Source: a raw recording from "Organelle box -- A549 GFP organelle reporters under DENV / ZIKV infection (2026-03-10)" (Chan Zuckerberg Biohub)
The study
Live human A549 lung adenocarcinoma cells, each well carrying one GFP-tagged organelle marker, were imaged in 3D every 6 h on a spinning-disk confocal, in two uninfected wells, one Dengue-infected and one Zika-infected well per marker.

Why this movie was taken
It is one of 31 uninfected control fields for the ACTB marker (wells A3 and B3; this is B3), a baseline for the infected wells. It was not chosen for any event. Left: GFP-tagged ACTB (actin cytoskeleton), a maximum projection that may not span the cells' whole depth, shown with gamma 0.7 and fixed contrast; the brightest parts can saturate. Right: label-free phase reconstructed from brightfield, one plane. There is no nuclear or infection channel. Four frames, at 0, 6, 12 and 18 h after the first; filming began a few hours after virus was added to the infected wells. Scale 0.353 µm per pixel. Cells can move, divide or detach unseen between frames. Bleaching, drift and focus are uncorrected, and fields of one well may overlap.

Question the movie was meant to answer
Without virus, how do cell number, shape, arrangement and the ACTB signal compare across 18 h, as a reference for infected wells?

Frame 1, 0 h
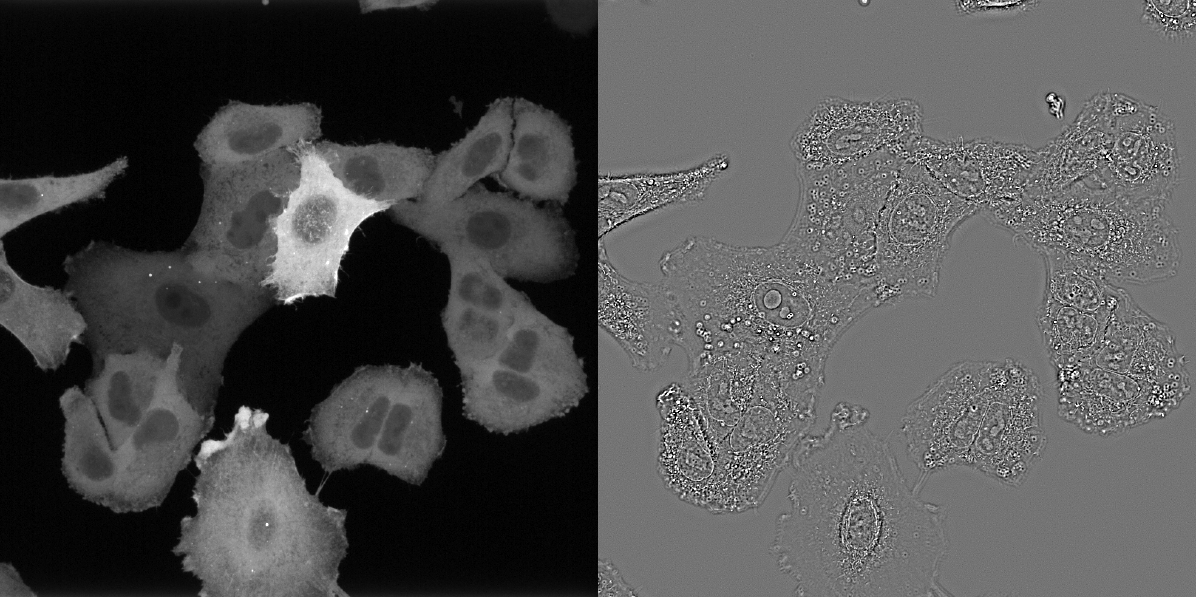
These are A549 lung adenocarcinoma cells, epithelial cells that spread on the substrate, crawl and form loose islands. Beta-actin cycles between a soluble monomer pool and filaments: polymerisation pushes edges outward, while myosin-bound filaments contract and hold tension. The GFP tag reports both pools, so diffuse signal need not be filaments. Without virus, this field asks how much shape, contact, number and ACTB signal change on their own over 18 h.

At the start the culture is subconfluent, with well-spread cells joined in a branching island beside open substrate. ACTB fills the cytoplasm and is lower over nuclei, as expected because exportin-6 actively exports actin from them [PMC6694222]. Short spikes and thin bright rims mark filament-rich edges, and few thick stress fibres stand out. The large lower cell carries knobby, ACTB-rich protrusions, probably ruffles or blebs, and thin strands link it to its neighbour, perhaps retraction fibres. One central cell is far brighter than the rest, more likely from higher tagged-actin expression than from more filaments; the mesh over its nucleus is probably cortical actin caught in the projection. Several nuclei lie in close pairs where ACTB shows little or no border, but phase contrast draws thin lines between them, so these are more likely adjoining cells, perhaps recent sisters, than binucleate ones. No cell is clearly rounded for mitosis.

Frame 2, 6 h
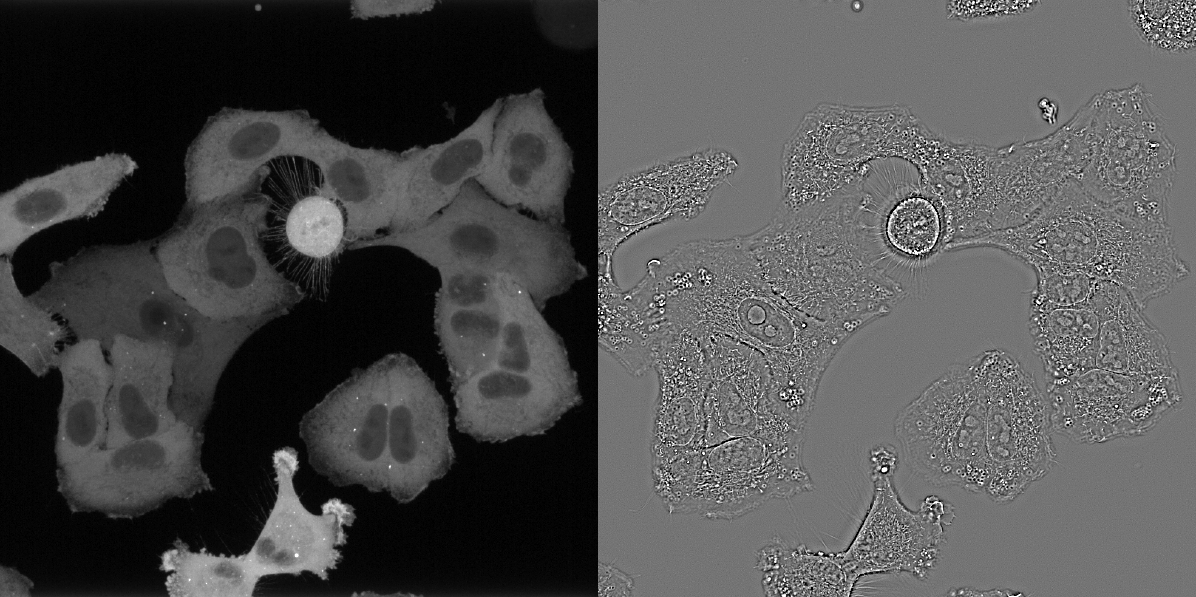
The brightest ACTB cell has pulled in its spread body and rounded into a sphere about 20 µm across, most likely for mitosis. In mitotic cells generally, adhesions are dismantled while cortical actomyosin tension and osmotic pressure make a sphere. Fine ACTB-positive retraction fibres still radiate from it to the substrate, marking its former footprint; in other epithelial cells such fibres guide the spindle and keep a memory of interphase shape [PMC7614879]. The oval nuclear area has gone, leaving only small irregular dark patches near the centre. That fits nuclear envelope breakdown, and the patches could be condensed chromosomes excluding actin, although DNA is unlabelled and cortex in the projection could mask a nucleus. Its smooth, unblebbed outline argues against death.

Where the large lower cell lay, two smaller bodies joined at a waist now each carry a nuclear area, two-lobed in one of them, with ruffled, ACTB-rich tips and straight fibres over vacated substrate. They are probably respreading daughters of an unseen division, though contraction plus a neighbour moving in is possible.

Elsewhere, the island remodels while staying joined: the cell with the lobed nucleus has spread over or against its dim neighbour, and borders sharpen in the lower-left group. An ACTB seam now runs between the isolated paired nuclei, supporting adjoining sisters over one binucleate cell.

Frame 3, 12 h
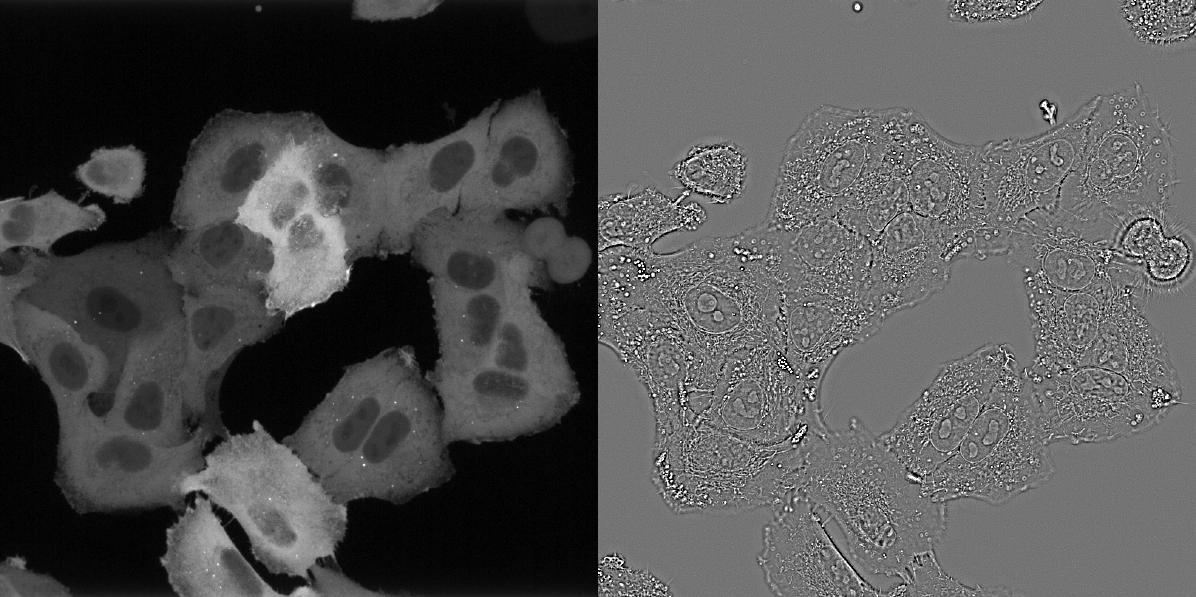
Proliferation and respreading now dominate. The brightest ACTB cell has flattened again where it had rounded, and its retraction fibres are gone. Two nuclei lie in the bright territory, and phase contrast draws a dark border between them, so the cell has most likely divided into two adjoining daughters whose border the even ACTB signal hides. Their ACTB-rich outer rim suggests renewed branched-actin protrusion, partly over neighbours.

In the right group one interphase nucleus has gone, and two attached spheres ringed by retraction fibres sit at its edge. This fits cytokinesis, when an actomyosin ring pinches the cell in two; the waist is still roughly 10 µm wide, so the furrow is probably not closed unless the daughters overlap in projection. Their ACTB is only a little weaker than their neighbours'. The lobed-nucleus cell is replaced by two similarly dim cells with smaller nuclei, probably daughters of an unseen division. At the left edge a compact cell now stands apart, tied to its neighbour by a thin strand, which could be a post-division bridge or a retraction fibre.

The two lower bodies have lost their knobby tips and spread broadly, strengthening the daughter interpretation. One now touches both the left group and the paired cells, which also meet the right group. These contacts close the ring, enclosing about 2,500 µm² of open substrate.

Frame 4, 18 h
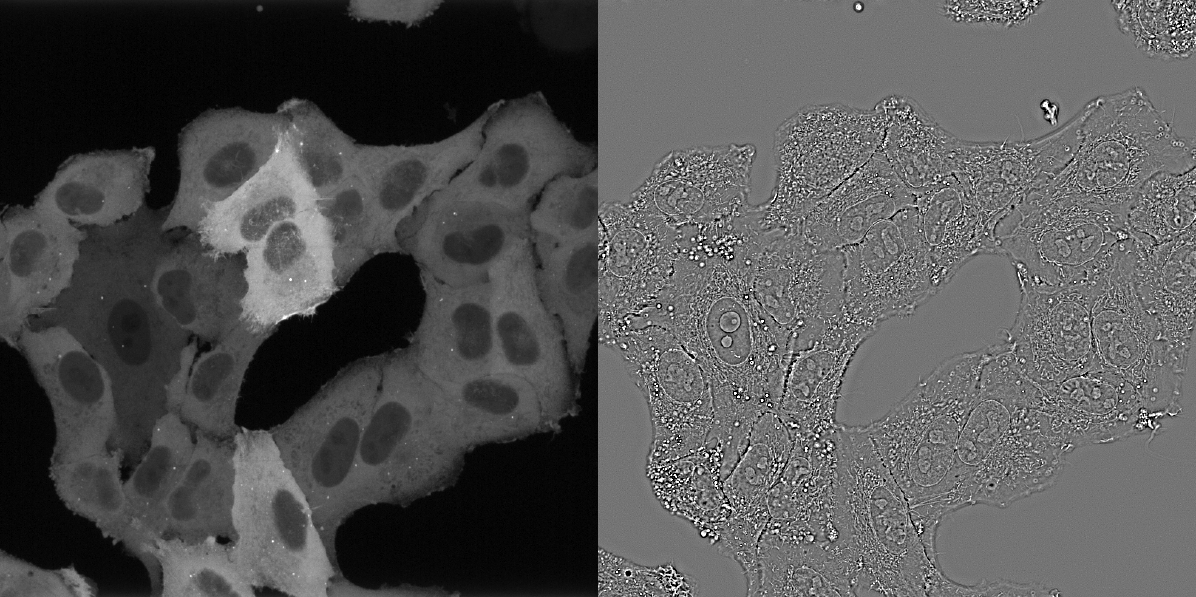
The island is consolidating as cells respread, migrate and seal contacts. The enclosed patch of open substrate has shrunk by about a fifth, to roughly 1,900 µm², and its outline is smoother. The left group, the paired-nucleus cells and the tip of the brighter lower cell between them still hold its lower end. Its smooth, mostly inward-curving margins suggest contractile tension, but most carry no thick ACTB cable. The brighter lower cell has lost its broad, spiky front and lies elongated between neighbours, consistent with crowding or contact-limited protrusion.

Two flat, nucleated cells lie where the attached spheres were, so these are probably daughters that completed division and respread. The compact cell at the left edge has also flattened and joined the island. In the brightest territory the border between the two nuclei remains clear in phase contrast, supporting completed division over failed cytokinesis. Beside it, where one dim neighbour had a single nucleus, two nuclei now lie with a border between them, probably another unseen division.

The lower-left group has rearranged and probably gained a nucleus; its thick, spiky-edged outer cell could be respreading or stressed. Bright and dim cells largely keep their ACTB ranks, pointing to lasting expression differences. The uninfected baseline is therefore far from static: division, rounding and new contacts occur without widespread ACTB loss or collapse, and cells now cover about 61% of the field, up from 45% at the start.

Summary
A549 cells use actin to spread, crawl and hold one another, then reorganise it to divide. At 0 h they form a subconfluent, branching island with ACTB throughout the cytoplasm and enriched at spikes and some edges. At 6 h the brightest cell has rounded, probably for mitosis, with retraction fibres marking its old footprint. Two smaller bodies with ruffled tips occupy the large lower cell's place. By 12 h the bright territory is flat again and holds two nuclei separated by a border visible in phase contrast, the lower bodies have spread, and a pair of attached spheres on the right suggests cytokinesis. The island already encloses a patch of open substrate. By 18 h two flat cells lie where the spheres were, a neighbour of the bright pair has probably divided too, and the enclosed patch is smaller. Actin thus appears to cycle from spread to rounded and back while the group largely stays connected. Filament assembly, tension and chromosome segregation were not measured, so the mitotic reading rests on shape, fibres, borders and nuclear areas.

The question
The movie answers this partly. Visible nuclei, counting each sphere as one, number roughly 20 at 0 and 6 h and about 25 at 12 and 18 h, but some cells cross the field edge, so this is not a growth rate. Cells cover about 45% of the field at first and 61% at 18 h. Shape varies reversibly: rounding at 6 and 12 h is followed by flattening at 12 and 18 h. Arrangement changes from a branched island with separate cells to a more continuous sheet, closed around a gap by 12 h. ACTB stays cytoplasmic and uneven between cells, without widespread loss or collapse. Its median level within cells falls about 15%, and by 12 to 16% in two other uninfected fields, which bleaching, thinner spreading or lower expression could each explain. For infected wells, occasional rounding, retraction fibres, ruffling or a modest ACTB decline alone would not indicate infection; this single field cannot set their normal frequency.

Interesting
1. The brightest ACTB cell apparently completes division, and both daughters stay far brighter than their neighbours at a similar level to each other. Very high tagged-actin expression therefore need not block rounding or cytokinesis, and expression seems to be inherited. Their border shows in phase but not in ACTB, so ACTB alone would score them as one binucleate cell. Confidence is moderate. Membrane and DNA labels, filmed every few minutes, would test this, and division success could be scored against ACTB level.

2. The large, dim cell on the left keeps one nucleus with the same prominent nucleoli from 0 to 18 h while brighter neighbours overlap or border it. It may be slow-cycling, polyploid or senescent, or simply between divisions. Its persistence is fairly clear; its state is a guess. DNA content, EdU and p21 staining would test this.

3. The enclosed gap, about 90 µm long, loses roughly a fifth of its area between 12 and 18 h, and its mostly inward-curving edges become smoother without a continuous bright ACTB cable. Cells may bridge it under tension, crawl in, or both. Confidence is moderate for shape and shrinkage, low for mechanism. Longer filming, filament and myosin labels, laser cuts and Arp2/3 or myosin inhibition would distinguish crawling from contraction.

